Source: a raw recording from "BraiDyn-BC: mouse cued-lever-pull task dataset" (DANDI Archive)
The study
A shared dataset in which 25 water-restricted, head-fixed mice learned over 15 sessions to pull a lever with the right forelimb within 1 s of a tone and hold it for water, during wide-field imaging of the dorsal cortex.

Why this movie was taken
It is one of many recordings collected to relate cortex-wide activity to movement and learning; nobody chose it for what it shows. Awake male VG1-GC#85 (VGluT1-Cre::Ai162, 116 days old), training day 9 of 15. GCaMP6s in excitatory neurons reports population calcium, not single cells, through intact skull. Left panel: blue-excited fluorescence, fixed contrast. Right panel: blue minus violet dF/F against each pixel's 25th percentile in the clip, -12.2% (black) to +33.6% (white); some blood-flow signal remains on vessels. Olfactory bulbs at top, visual cortex at bottom, left hemisphere on left. The clip runs 0 to 59.4 s, 199 frames about 0.3 s apart, each averaging 9 raw frames, so faster changes are blurred. Spatial scale not recorded. Tones with successful pulls: 13.1, 56.0 s (water 13.4, 56.5 s); missed tones: 3.9, 8.6, 28.1, 32.9, 38.4, 44.4, 51.3 s. Lever pulls, licking and body movement also occur outside rewarded trials.

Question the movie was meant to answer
How, if at all, does activity across the dorsal cortex vary with tones, pulls, licking, water and body movement?

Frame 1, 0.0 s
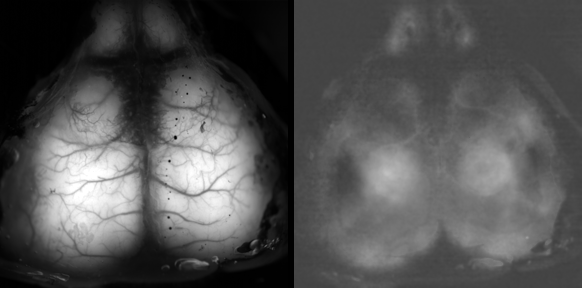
The cortex of an awake mouse is being read through the skull, with both hemispheres, the olfactory bulbs in front and visual areas behind. GCaMP6s in glutamatergic neurons brightens as spiking and synaptic input raise calcium. Each spot pools many cells and their neuropil, and the indicator's slow decay stretches brief bursts over a second or so. Neighbouring areas handle different body parts and senses, and callosal fibres and shared thalamic and neuromodulatory input link the two sides. The experiment asks how these areas are recruited when a tone prompts a right-forelimb pull, which should engage left sensorimotor cortex most directly, and when the mouse licks, drinks or moves.

No tone has sounded, but the lever record shows a pull as the clip opens. Excitatory populations are raised in two mirror-image patches midway along the hemispheres, slightly more on the left (about 19% against 16%), probably limb and trunk somatosensory cortex. In other mice pulling a lever for water, limb somatosensory cortex was generally the area most informative about upcoming pulls (PMC9671502), so the pull and its bracing are the likeliest drive. A strip lateral to each patch stays near baseline; on the left it lies where right whisker-pad stimulation excites this animal's cortex, so it is probably barrel cortex. The olfactory bulbs and visual cortex are moderately active and frontal cortex is near baseline.

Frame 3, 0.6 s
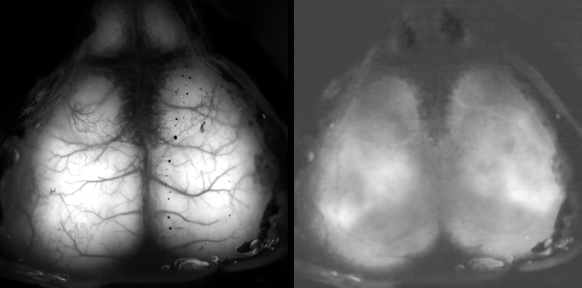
The excitatory cortex moves from the pull-related focal state into a broad bilateral activation, with no tone yet to trigger it. Through 0.3 s the two limb/trunk patches strengthen mostly in place. By 0.6 s calcium has risen across both hemispheres, including frontal cortex and the previously low barrel strips. A second pair of strong foci appears posterolaterally, between barrel, auditory and visual areas, while medial posterior cortex rises less.

The lever record shows a pull only at 0.0 s and the load sensor shows above-average body movement over these two seconds, while the lick sensor is silent. The order therefore fits a lever and body movement that first engages limb cortex, then whisker and face areas, with arousal-related neuromodulation raising excitability widely. The wave keeps growing to 0.9 s, after the pull is recorded, so it is more than the limb command itself, and an internally generated component remains possible.

The olfactory bulbs instead fall from above baseline to about or below it within 0.3 s. That is fast for GCaMP6s decay, so brain motion or blood-flow residue may contribute alongside any change in sniffing.

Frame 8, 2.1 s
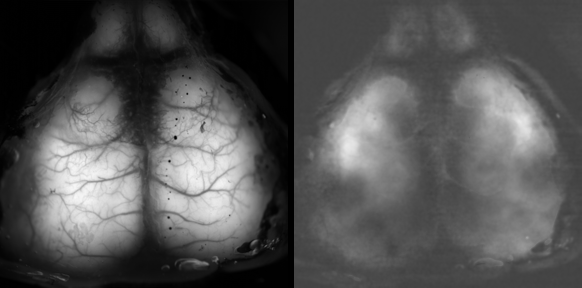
The excitatory cortex hands its peak activity forward and outward, from limb/trunk and posterolateral areas to an anterolateral band in both hemispheres, probably mouth, nose and forelimb sensorimotor cortex with adjoining lateral frontal cortex. The earlier foci are still strong at 0.9 s. The anterolateral band stands out by 1.2 s, is strongest around 1.5 to 1.8 s (about 30%) and is lower by 2.1 s, while medial and posterior cortex drops toward baseline. Barrel cortex just behind the band falls early, so the recruitment is regional, not merely a global arousal rise.

Neither the lick sensor nor the lever registers anything here, so spout licking and pulling do not explain the band. Grooming, chewing, nose or paw movement away from the sensors, or settling after the pull, would fit, and a spontaneous travelling wave could look similar. The near-symmetry also argues against a purely right-forelimb command.

The olfactory bulbs stay low until about 1.5 s, then rise above baseline. This slower swing makes a one-frame motion artefact less likely, but sniffing and blood flow both remain possible causes.

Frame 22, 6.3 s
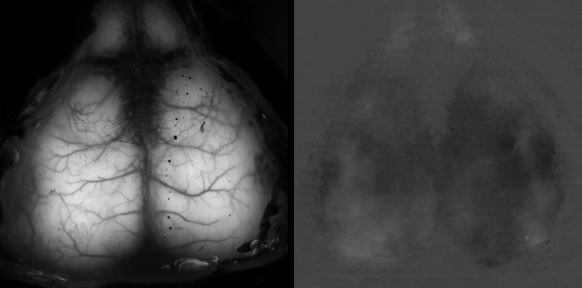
The excitatory cortex holds its face and forelimb activity without licking or pulling, is recruited broadly after the missed 3.9 s tone, then goes quiet. The anterolateral band never falls below about half its peak and is still strong at 3.6 s while posterior cortex stays low. The lick sensor and lever are silent throughout, so the band reflects some other face or limb movement, or internally sustained activity.

By 4.2 s the band weakens slightly and medial posterior cortex, probably retrosplenial, rises on both sides. At 4.8 s calcium is high across both hemispheres, peaking at about 31% in left barrel cortex against 19% on the right. The tone may have triggered orienting, whisking or arousal; the lever does not move, so the left bias is not a failed pull and fits right-sided whisker input better. The similar activation at 0.6 s needed no tone, so coincidence remains possible. The left olfactory bulb dips most during the broad activation, hinting at a shared change in sniffing or movement.

Lateral and retrosplenial activity lingers at 5.7 s. By 6.3 s most cortex is below baseline just as a brief lick bout begins, so licking by itself does not raise dorsal cortex here; delayed blood-flow residue could deepen the dip.

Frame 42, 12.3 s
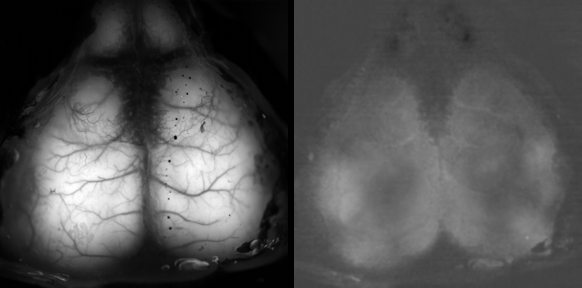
The excitatory cortex alternates between bilateral troughs and regional activations with little sign of tone or lick control. The quiet phase bottoms out near 6.9 s in lateral sensorimotor areas, including barrel cortex, while the mouse is licking. The anterolateral face/forelimb band is active by 8.1 to 8.4 s, so the missed 8.6 s tone cannot have started it, and neither lever nor lick sensor registers anything. At 9.3 s the band persists while posterior cortex falls, with no broad response like that after 3.9 s, which weakens my suggestion that the earlier tone was the trigger.

By 10.2 s calcium is low across both hemispheres, reaching the display floor on both sides, during some of the stillest seconds so far on the load sensor. Medial frontal and anterior retrosplenial cortex recover first, at 11.4 s, while lateral areas stay low; by 12.3 s activity is broad, strongest in left barrel and posterolateral areas, with one lick contact, before the next tone. The bulbs again dip around this activation.

Withdrawal of movement-related and arousal drive would fit this trough, but slow synchronised waves of quiet wakefulness, through shared thalamic and callosal input, are also plausible. Residual blood flow may deepen it.

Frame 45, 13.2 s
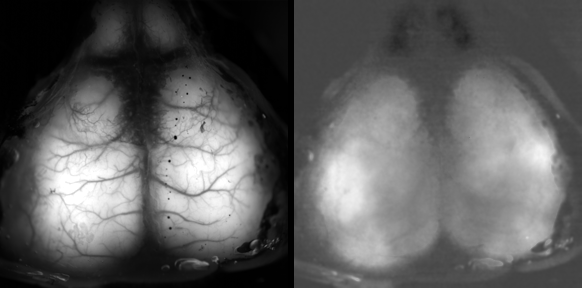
The excitatory cortex is already building a broad activation before the 13.1 s tone, so the successful pull arrives on a rising wave rather than starting it. From 12.6 s calcium climbs in lateral cortex on both sides, mainly whisker somatosensory cortex, with secondary somatosensory and auditory cortex perhaps included. By 12.9 s anterolateral frontal cortex is rising too, while midline cortex, probably anterior retrosplenial, eases back. At 13.2 s lateral and frontal activity is stronger still, and right central somatosensory cortex has joined.

The lick sensor registers one contact at 12.2 s and a bout from the tone onward, but the lever moves only at 13.3 s, so most of this rise precedes the pull. An aroused, anticipating or already moving mouse would fit, and the tone's own contribution cannot be separated this early with slow GCaMP6s. Strong activity on both sides, without a distinct left forelimb focus, suggests whole-body or facial engagement more than an isolated right-limb command.

The bulbs fall deepest at 12.9 s and partly recover while cortex keeps rising, so their dip is not simply the cortical signal inverted; sniffing, blood flow or motion remain candidates.

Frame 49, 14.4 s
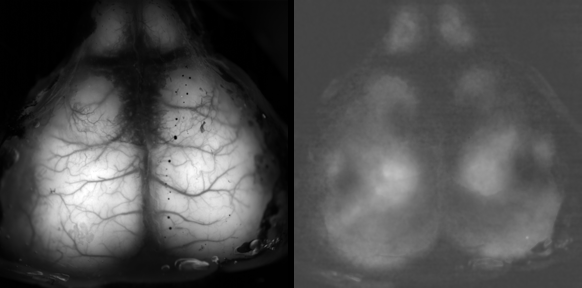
The excitatory cortex narrows from broad engagement to limb and trunk somatosensory areas as the mouse pulls and holds the lever from 13.3 s and drinks the 13.4 s water. Central foci appear in both hemispheres by 13.5 s. The left one is brightest and most compact at 13.8 s (about 27% against 22% on the right), while barrel cortex, the strongest left area at 13.2 s, is already fading; it nears baseline by 14.4 s. Frontal cortex weakens too, leaving faint anterior patches.

Pulling and holding the lever, with postural bracing and limb feedback, probably drives these foci; similar patches were active with the pull at 0 s. The left excess fits right-limb use, but the strong right partner suggests wider body engagement. Barrel cortex falls fast for GCaMP6s, so its firing probably dropped sharply, perhaps as whisking stopped, with delayed blood-flow residue possibly adding to the loss.

The mouse licks throughout, from 13.1 s, yet the anterolateral band does not form, so that band is not a licking signal. The bulbs rise above baseline as cortex declines, perhaps as sniffing changes.

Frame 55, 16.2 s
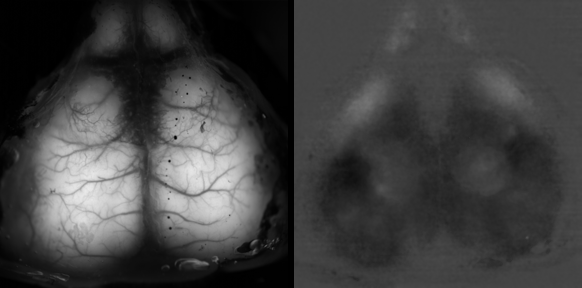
The excitatory cortex holds its limb and trunk state for as long as the lever is held, then switches within about half a second of release to the anterolateral face/forelimb band. Through 15.6 s both central foci persist while slowly weakening, the left posterolateral strip lingers, and barrel cortex sinks. The lever is down until 15.5 s and licks stop at 15.4 s, so this plateau probably reflects holding, bracing and limb feedback more than indicator decay. Between 15.6 and 16.2 s the foci collapse and most of both hemispheres falls below baseline, lowest in left barrel cortex, as a modest band stands out on both sides.

This opposite change argues against a uniform loss of signal. The limb areas are probably losing drive as the paw lets go and the body stills: the load sensor drops to a tenth of its session average over 16 to 18 s. The band comes after the last lick, so it does not mark licking; swallowing, chewing or paw withdrawal remain possible. Delayed blood-flow residue could exaggerate the trough. The bulbs fade gradually, without the cortex's abrupt drop.

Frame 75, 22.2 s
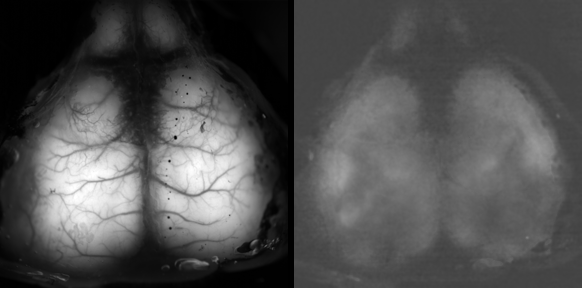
The excitatory cortex runs through two trough-and-recovery cycles without a tone, each around a self-initiated pull. The anterolateral band weakens by 17.1 s as both lateral somatosensory areas, including barrel cortex, sink in a nearly still mouse. Medial frontal cortex rises by 18.3 s, just before pulling and licking begin at 18.5 s, while the lateral areas stay low. By 19.2 s small limb/trunk foci and frontal cortex are active on both sides as the lever is held; after its release at 19.5 s most of the cortex falls together by 20.1 s. Medial areas again recover first, leaving deep lateral troughs at 21.3 s, just before a brief pull at 21.4 to 21.7 s that brings no separate limb focus. Broad activation follows at 22.2 s.

This medial-first recovery repeats the order seen before 12.3 s and could include motor preparation, but three examples cannot separate that from shared thalamic and callosal drive. Lateral areas may be silenced longer, though vessel-like edges on the right suggest blood-flow residue deepens their trough. The pulls argue against a purely internal rhythm.

The bulbs dip at 18.3 s but are raised with cortex at 22.2 s, so their relation to cortex is not fixed.

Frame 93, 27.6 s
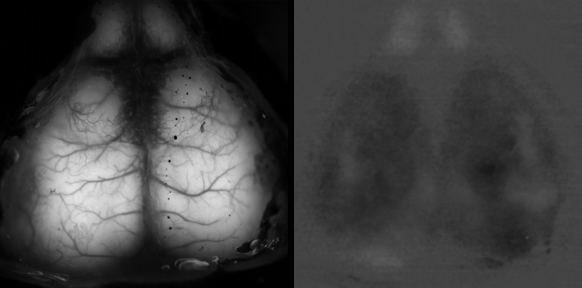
The excitatory cortex replays much of the sequence seen around the rewarded pull, and again the mouse is pulling and licking, from 23.1 to 24.2 s, though no tone or water comes. Broad activation peaks near 23.4 s, then narrows to paired limb/trunk foci while barrel cortex falls below its active surroundings on both sides. The foci outlast the pull, staying strong to 25.8 s, while body movement is well above average. Lateral cortex is recruited again by 25.8 s, most strongly in right barrel cortex, before activity moves into the anterolateral face/forelimb band at 26.7 s as midline cortex drops.

This repetition strengthens the link between the foci and pulling, and shows that neither tone nor reward is needed. Their persistence after release suggests bracing, limb feedback or continued body movement adds to the lever action. The band again appears without a lick, 2.5 s after licking stopped. The selective barrel dip suggests whisker input or local firing dropped while the limb areas stayed engaged.

By 27.6 s both hemispheres are mostly below baseline, although licking has resumed. That fall is fast for GCaMP6s, so blood-flow residue may add to synchronised silencing. The bulbs stay raised, so the loss is not a uniform signal change.

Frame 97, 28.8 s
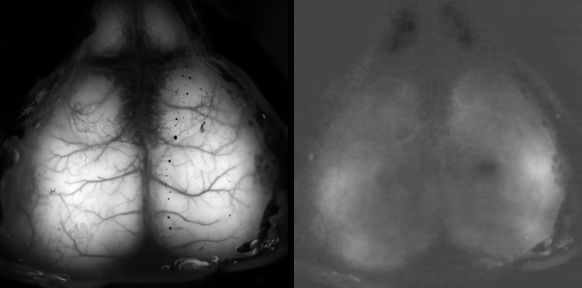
The excitatory cortex swings from a deep trough into lateral-led activation just after the missed 28.1 s tone, the best candidate so far for a tone-linked response. Frontal and sensorimotor areas are lowest at 27.9 s, while posterior medial cortex has already begun to recover, so part of the rebound may precede the tone. Between 28.2 and 28.5 s calcium rises in lateral cortex on both sides, and by 28.8 s it is strongest in right lateral cortex, with frontal cortex joining.

The lateral foci mirror each other in the barrel region, well in front of the posterolateral auditory territory. Orienting or whisking prompted by the sound would therefore fit better than a direct auditory response, with secondary somatosensory cortex possibly included. Unlike the medial-first recoveries without tones, lateral areas dominate here, but they also rose before the 13.1 s tone, so an internally timed rebound remains possible. The lever does not move and the right bias does not suggest a right-forelimb command.

A small right central somatosensory patch stays low, perhaps from local silence or blood-flow residue. The bulbs drop only at 28.8 s, after cortex begins rising, as a sniffing change might produce.

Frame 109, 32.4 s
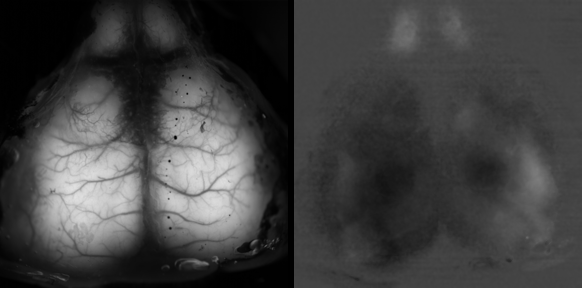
The excitatory cortex shifts from bilateral engagement to the most one-sided burst so far, about 3 s after the missed tone, with lever and lick sensor silent. Through 30.0 s calcium is high in lateral and frontal cortex on both sides while posterior cortex falls. Right barrel cortex, perhaps with adjoining secondary somatosensory cortex, then intensifies from 30.6 s and peaks near 31.2 to 31.5 s at or above the 33.6% display limit, against about 9% on the left. A right medial frontal focus, probably whisker or secondary motor cortex, accompanies it, and posterior, presumably visual, cortex brightens on both sides, more on the right.

In other mice, whisker deflection excites whisker sensory and then motor areas (PMC8285666), so left whisker or face contact, perhaps grooming, would fit; a local spontaneous burst is also possible. This side is opposite to that expected for a right-forelimb pull. The same right site was active at 28.8 s, so its return without a tone weakens my sound-driven reading.

By 32.4 s both hemispheres have fallen, deepest in the paired limb/trunk areas, leaving a right lateral remnant, partly indicator decay. The raised bulbs argue against uniform signal loss.

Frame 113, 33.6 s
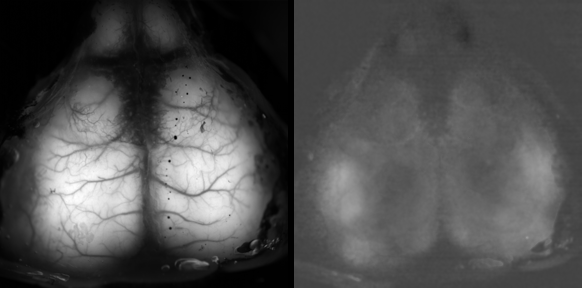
The excitatory cortex rebounds from a bilateral trough into lateral-led activation around the missed 32.9 s tone, closely repeating the sequence at 28.1 s. Frontal and sensorimotor areas are still deeply low at 33.0 s, while midline and part of posterior cortex are already recovering. By 33.3 s calcium has risen across posterior and lateral cortex. At 33.6 s it is strongest in barrel cortex on both sides, perhaps with secondary somatosensory cortex, and frontal cortex has joined.

This second occurrence strengthens the tone-linked reading I weakened at 32.4 s, through orienting or whisking rather than auditory cortex itself, since the foci again sit in the whisker field. Lever and spout are untouched, so neither a pull nor licking starts it. The early posterior recovery, and the similar lateral rise before 13.1 s, still allow an internally timed rebound that the tone merely joins or amplifies. The left focus is now prominent, so the earlier right bias is not a fixed part of the response.

The central limb/trunk areas lag, consistent with sensory engagement without a pull. Bright vessel outlines at 33.3 s show that blood-flow residue contributes near the midline. The bulbs again drop after cortex starts rising, perhaps as sniffing changes.

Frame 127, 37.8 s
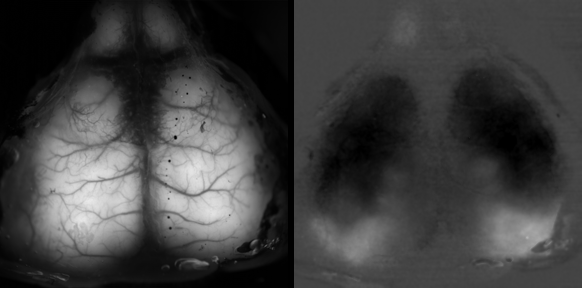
The excitatory cortex runs its familiar sequence once more, now around licking from 33.9 s and a brief unrewarded pull at 34.5 s, but ends by separating visual from sensorimotor cortex. Broad activation at 34.2 s, strongest in barrel and neighbouring lateral areas, narrows by 35.1 s to paired limb/trunk foci and a right posterolateral strip. The foci follow the pull by about half a second, again linking them to limb action whether or not water follows. They fade before lateral cortex, mainly left, engages again at 36.3 s with a short lick bout. By 37.2 s the anterolateral face/forelimb band is only a faint remnant.

By 37.8 s frontal and lateral sensorimotor cortex are deeply low on both sides, while posterolateral, presumably visual, cortex stays raised at 10 to 13%. This spatial opposition argues against uniform arousal or signal loss. Sensorimotor firing probably drops as movement ends, while eye movement, visual input or spontaneous activity keeps visual areas engaged; blood-flow residue may deepen the trough. No tone accompanies this switch.

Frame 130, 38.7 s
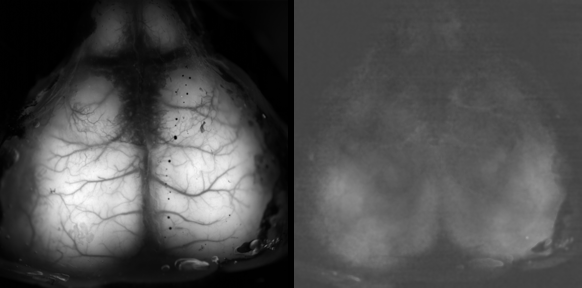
The excitatory cortex climbs out of its sensorimotor trough into another posterior- and lateral-led activation around the missed 38.4 s tone, the third such sequence after 28.1 and 32.9 s. At 38.1 s frontal cortex and probable forelimb, face and barrel areas remain deeply low and the visual activity fades. At 38.4 s calcium jumps across both hemispheres, including retrosplenial and posterior cortex, leaving shrinking sensorimotor lows. By 38.7 s barrel cortex is among the strongest areas on both sides, while central limb/trunk areas lag.

This time licking starts at 38.3 s, just before the tone, and the lever stays still, so licking, a shared arousal change and the tone cannot be separated. The rebound is as large as after the two earlier tones, but rises of about 6 to 8% within a second also left the troughs at 6.9, 17.7 and 20.7 s without a tone. If tones require a still lever, they would tend to fall in quiet phases, making tone and rebound coincide; that is a guess.

The bulbs, raised at 38.4 s, again drop after cortex starts rising, perhaps as sniffing changes.

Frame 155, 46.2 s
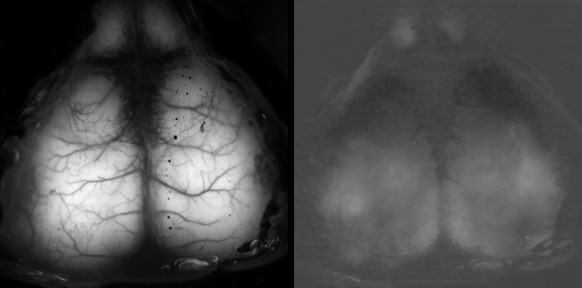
The excitatory cortex completes its familiar sequence during a lick bout lasting 38.3 to 45.0 s, with a pull at 40.1 to 40.7 s. Activity is broad by 39.9 s, with strong posterolateral, presumably visual, areas and a right face/forelimb focus, then concentrates in paired limb/trunk areas from 40.2 s, strongest on the left at 41.1 s. Their onset with the lever supports the pull link; the left excess fits the right forelimb, and the strong right partner wider body engagement. The foci fade through 42.6 s, and right barrel cortex rises again near 43.5 s, leaving lateral and posterolateral patches at 43.8 s.

The same licking spans active, focal and nearly flat states, so lick contacts alone do not set cortical level. At 45.0 s, 0.6 s after the missed 44.4 s tone, most cortex sits near or below baseline, with lateral patches strengthening only slowly. Posterior, retrosplenial and central areas recover by 46.2 s, after licking stops, while frontal and anterolateral cortex stay low. This weakens my tone-driven reading of the earlier rebounds: tones may act only when cortex is ready to rebound, or merely coincide with other changes.

The bulbs are bright during the broad activation and low at 43.8 s, again showing no fixed relation to cortex.

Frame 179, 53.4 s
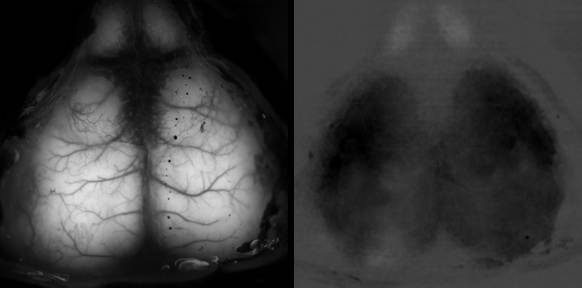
The excitatory cortex first runs a posterior-weighted wave without a tone but with a pull and the strongest body movement of the clip, then a focal bilateral burst after the missed 51.3 s tone, and finally falls into a deep trough. At 47.4 s, as the lever is pulled, posterolateral and central limb/trunk areas are strong while anterolateral frontal cortex stays low, so body and limb engagement need not recruit the face/forelimb areas. Visual areas stay active at 48.6 s, strongest on the right, which may reflect visual input, eye movement or spontaneous activity. By 49.8 s only lateral and posterior patches remain.

Faint lateral strips are present at 51.0 s, before the tone; by 52.2 s, as licking resumes, they have become compact paired foci along the inner front edge of barrel cortex, with modest frontal activity. Bilateral whisking or orienting would fit, perhaps amplified by sound, but the pre-tone start argues against the tone as sole cause. The lever stays still; a small ring-like left limb focus appears at 52.8 s as the strips fade.

By 53.4 s nearly the whole cortex is low, deepest in lateral sensorimotor areas, although licking continues, probably synchronised silence deepened by blood-flow residue. The bulbs are still above baseline but falling.

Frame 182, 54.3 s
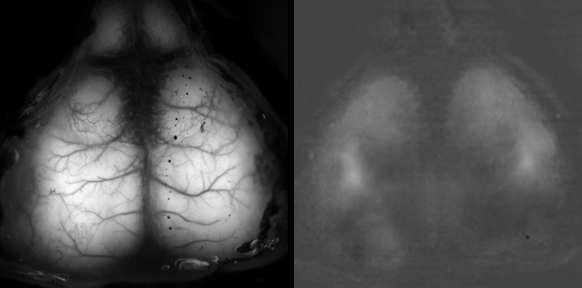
The excitatory cortex rebounds from its deep trough into a lateral and frontal activation with no new tone, 2.4 s after the last one and well before the next. By 53.7 s the frontal poles and midline are already back near or above baseline, and a left focus in barrel cortex emerges while the sensorimotor areas just ahead of it remain low. That focus is strong by 54.0 s. Its right partner follows, and by 54.3 s both are bright as calcium fills frontal and anterolateral cortex; central limb/trunk and most posterior areas stay near baseline.

The lever is still and licking ends at 54.0 s, so neither drives this; the load sensor shows strong body movement over the next two seconds. Bilateral whisking or orienting, with whisker input exciting barrel cortex and its motor partners, would fit, as would a spontaneous rebound. The limb areas stay quiet despite that movement, so general movement alone does not produce their foci. My contrast between lateral-led rebounds at tones and medial-first ones without them no longer holds, which further weakens the tone-driven reading.

The bulbs fall from 52.8 s, while cortex is itself still falling, and reach baseline as it rises, so their drop does not wait for the cortical rebound.

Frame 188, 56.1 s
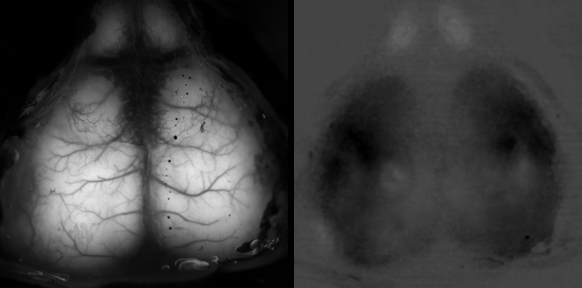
The excitatory cortex shuts down from frontal areas backward just before the 56.0 s tone, so this successful trial begins in a deep trough rather than on the rising wave seen at 13.1 s. Frontal activity fades from 54.9 s while the paired strips along barrel cortex persist and left posterolateral, presumably visual, cortex brightens modestly. By 55.5 s the left strip is failing and the right still strong. By 55.8 s frontal and lateral sensorimotor cortex has dropped steeply on both sides, probably as firing falls synchronously, with blood-flow residue adding depth. Lever and lick sensor are silent, but the load sensor is high over these two seconds, so this trough does not simply mark a still mouse; an end to whisking remains a guess.

One small ring-like left focus, probably hindlimb or trunk somatosensory cortex, appears at 55.8 s against this fall and weakens by 56.1 s. A slight postural movement or local burst could drive it; it precedes the tone and the lever.

At 56.1 s no tone response has appeared, and neither licking nor the pull has started. The bulbs rise from 54.6 s and stay raised, perhaps with sniffing.

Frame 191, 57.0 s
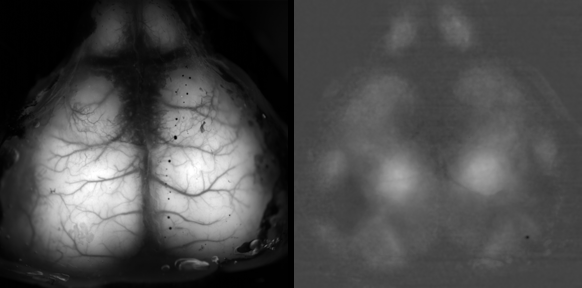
The excitatory cortex climbs out of its trough straight into paired limb/trunk somatosensory foci as the mouse licks from 56.2 s, pulls from 56.5 s and receives water at 56.5 s. By 56.4 s the trough has largely lifted, with central and medial posterior cortex slightly raised and small lateral sensorimotor lows remaining. Both foci stand out by 56.7 s and are stronger and compact at 57.0 s (about 16% and 14%), with moderate frontal activity and small far-lateral patches, probably secondary somatosensory cortex. Left barrel cortex and the anterior midline stay comparatively low.

The same foci formed with the rewarded pull at 13.3 s, which began on a rising wave, and with the unrewarded pulls at 23.1, 34.5 and 40.1 s. Their return here from a trough, without a preceding lateral-led wave, ties them to the pull rather than to the tone, the reward or the starting state. Bracing, holding and limb feedback would fit, and the almost equally strong right focus favours wider body engagement over an isolated right-limb command.

The bulbs stay raised, so their drop does not accompany every rebound.

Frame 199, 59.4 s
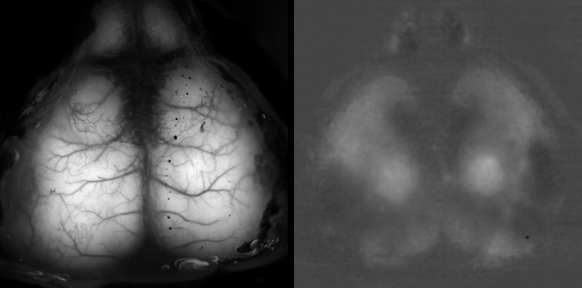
The excitatory cortex sustains its limb/trunk engagement for about 2 s after water, while the lever is held, then begins adding the anterolateral face/forelimb band. Rather than simply decaying, both central foci strengthen from 57.3 to 58.5 s, to about 23% and 25%, so neurons there are probably still being driven by holding, bracing or limb feedback; the lever is released at 58.2 s. Barrel cortex beside them stays low while posterior cortex rises modestly by 58.2 s. The foci weaken by 59.1 s, and at 59.4 s the band brightens on both sides while medial frontal cortex stays low.

The band appeared about 2.8 s after water in the first rewarded trial and 2.9 s here, but both times licking and pulling had already ended, and earlier bands came with no water at all. It may follow the end of a movement bout, through paw withdrawal, posture, chewing or swallowing, rather than drinking itself. The foci persist this time, so their collapse is not required for the band.

The bulbs drop between 58.5 and 59.1 s, before the band brightens, perhaps as sniffing changes.

